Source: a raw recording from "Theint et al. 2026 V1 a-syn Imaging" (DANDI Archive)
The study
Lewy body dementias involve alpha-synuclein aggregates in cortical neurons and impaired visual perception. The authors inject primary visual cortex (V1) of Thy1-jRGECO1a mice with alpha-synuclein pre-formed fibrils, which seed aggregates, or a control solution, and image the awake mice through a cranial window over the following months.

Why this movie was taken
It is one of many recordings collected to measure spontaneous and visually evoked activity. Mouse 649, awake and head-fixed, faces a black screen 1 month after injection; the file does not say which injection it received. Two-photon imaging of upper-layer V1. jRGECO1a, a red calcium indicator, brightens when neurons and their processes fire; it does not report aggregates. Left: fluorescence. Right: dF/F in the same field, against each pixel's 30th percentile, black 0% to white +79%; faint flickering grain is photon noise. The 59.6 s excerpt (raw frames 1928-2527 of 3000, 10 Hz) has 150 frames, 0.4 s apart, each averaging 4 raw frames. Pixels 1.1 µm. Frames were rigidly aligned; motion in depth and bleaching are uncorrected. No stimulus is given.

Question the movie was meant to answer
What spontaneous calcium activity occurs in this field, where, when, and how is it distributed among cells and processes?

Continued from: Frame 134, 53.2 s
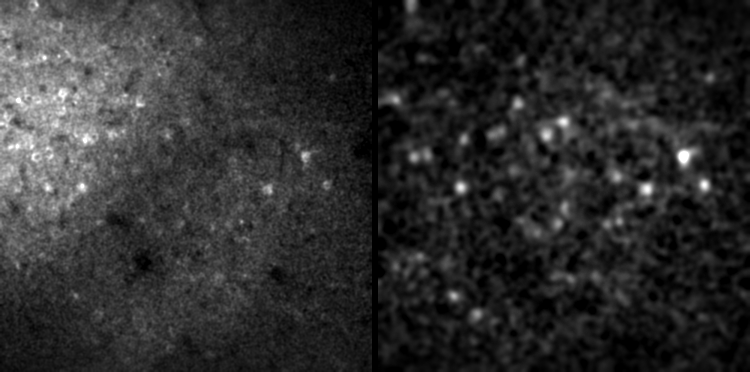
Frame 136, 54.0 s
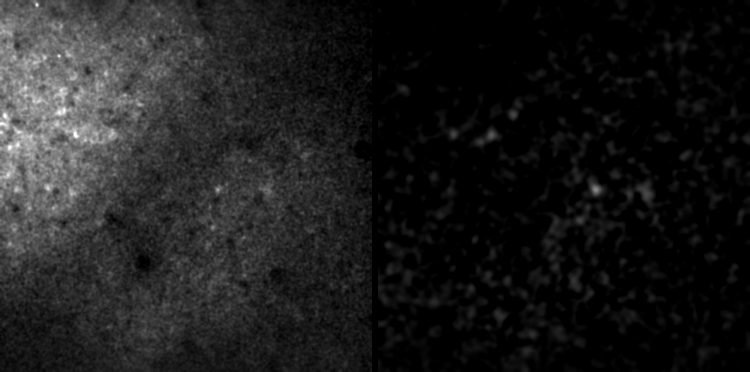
The broad set of active cells collapses within 0.4 s, as this fast indicator allows when firing stops together. By 53.6 s the brightest dim-region cell falls from saturating to about half, one of its two neighbours to less than half, and the other is lost. Their joint rise and fall suggests a common input that switched off, although each cell's fall also depends on when its last spikes came.

Two cells at the densely labelled corner's margin go against the fall: one holds its signal and the other brightens to become the strongest at 53.6 s. They were probably still spiking. Both are weak by 54.0 s.

By then neuropil is back at baseline and many somatic outlines are gone, as expected once cytoplasmic calcium has been cleared. The vessels and dark nuclei keep their usual appearance, so the dark moment is probably a real lull in this field, though not proof that every cell is silent. One dim-region spot rises against it, probably a cell firing on its own.

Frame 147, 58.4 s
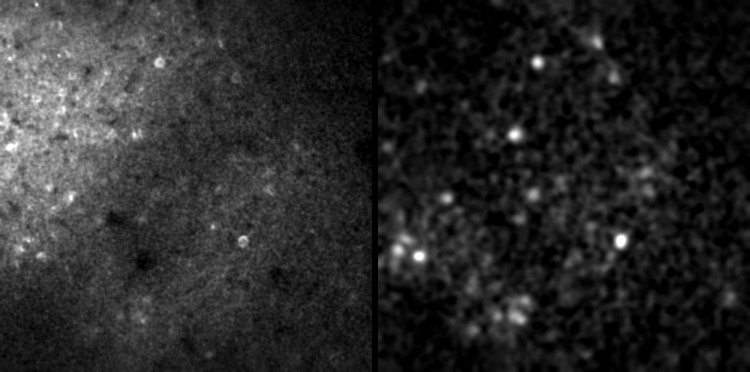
Isolated neurons fire through a long quiet spell, then a scattered group of about a dozen becomes active. The corner-margin soma that brightened at 53.6 s, weak at 54.0 s, climbs again by 54.4 s and stays strong from 54.8 to 55.6 s. Meanwhile a ring-shaped soma in the dimmer tissue flares at 54.8 s and fades, so the margin cell was spiking on its own schedule. It drops to about a quarter by 56.0 s, as calcium clearance predicts. A cell at the field's edge is active at 56.8 s, but only weak spots remain by 57.6 s.

The next bout builds in two steps: at 58.0 s neuropil rises and two dim-region cells light up, one of them the ring-shaped soma from 54.8 s, and by 58.4 s compact signals appear across both regions, including a cluster at the corner's far margin and another below the probable vessel. Neuropil rises most around those clusters, and spillover from the active tissue probably blurs the vessel gap. Shared drive, perhaps arousal or movement, is the likelier source. Fine resting detail differs slightly at 58.4 s, so a small focus change may enlarge the apparent group.

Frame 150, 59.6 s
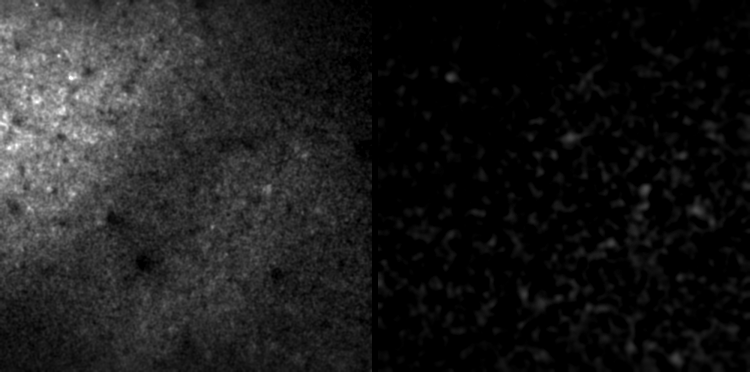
The scattered group winds down over about a second, then the whole field goes dark. Three cells fade in place: the brightest dim-region soma, a soma at the corner's edge toward that tissue, and one at its far margin. All are weaker at 58.8 s and weak or faint by 59.2 s. Because the indicator itself fades in a fraction of a second, this slower, stepwise decline suggests that their firing tapered off rather than stopping at once. Neuropil is still raised, by about 10%, at 58.8 s.

At the corner's inner margin, one bright soma drops to faint by 58.8 s as a neighbour brightens, then fades through 59.2 s. The neighbour is the soma that fired at 54.4-55.6 s, so this is probably sequential firing.

By 59.6 s neuropil is back at baseline and only faint spots remain, mostly in dim tissue. The silent cell bodies, dark nuclei and vessels look as they did before the bout, so the darkness probably marks a real lull, as at 54.0 s, although single spikes or activity out of the plane could be missed.

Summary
Upper-layer V1 neurons fired in brief, scattered, shifting bouts without a given stimulus. Spikes admit calcium, jRGECO1a brightens, and the signal fades as pumps clear it, halving in about 110-180 ms in Thy1-jRGECO1a mice [PMC6181368]. Early on, a few somata took turns and some returned (1.2-19.6 s), with one corner cell bright while neuropil fell (4.0-4.4 s). Group events followed at 27.2, 30.4, 31.2 and 37.2 s, with lulls between them. Activity was densest from 41.2 to 49.2 s, beginning with a neuropil rise that lasted about a second. Wider sets appeared at 50.4, 52.8-53.2 and 58.4 s, and the field returned to baseline near 49.6, 54.0 and 59.6 s.

Frames with raised neuropil held about five clearly active spots, against one when neuropil was at baseline. Falls within 0.4 s fit this indicator's decay, and the resting anatomy stayed nearly constant, so most group events were probably real shared activity. Small changes near 26.8 s, 40.8-43.6 s, 53.2 s and 58.4 s leave room for slight depth movement. Recurrent input, arousal or movement could drive the pattern; none was measured.

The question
The movie answers this largely. Clear spontaneous signals are sparse and mostly somatic, last from under half a second to a few seconds, and occur in both the densely labelled corner and the dimmer tissue. The corner holds about half the clear signals in about a quarter of the field, though dim tissue is harder to read. The active set keeps changing, though some cells return. Neuropil pulses of 10-20% are brief and uneven: strongest in far dim tissue at 14.4 and 50.4 s, beside the corner at 37.2 s. Individual processes are rarely resolved; 41.2 s shows one possible example.

Synchrony is limited by the 0.4 s averaging, and a dark frame doesn't prove silence. The movie says nothing about fibril effects.

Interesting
1. One corner soma recurs in the same place, within about 2-3 µm, at 1.2-4.8, 15.6, 26.4-29.2, 30.0-32.0, 34.8-36.8, 41.2-45.2 and 51.6 s, sometimes with the group and sometimes alone. It may be unusually excitable or strongly driven. I'm confident of its identity, less so of the cause. Track it across recordings, then patch it to measure excitability.

2. Neuropil and scattered somata brighten together in brief pulses that are centred in different parts of the field. Arousal or movement could send shared input; brain movement could also add brightness. A shift of a few microns changes somata relatively little but small structures a lot [PMC7318612]. I'm fairly confident that the somatic part is neural. Record pupil and running, add a calcium-independent label, and image several planes.

3. A few tiny resting points inside the corner persist from 0.0 to 59.6 s without clear dF/F signals of their own. They may be indicator trapped in lysosomes, which is reported in Thy1-jRGECO1a lines [PMC6181368]. I'm only weakly confident; lysosomal co-staining (LAMP1) would test it, with phosphorylated alpha-synuclein staining to check any relation to aggregates.

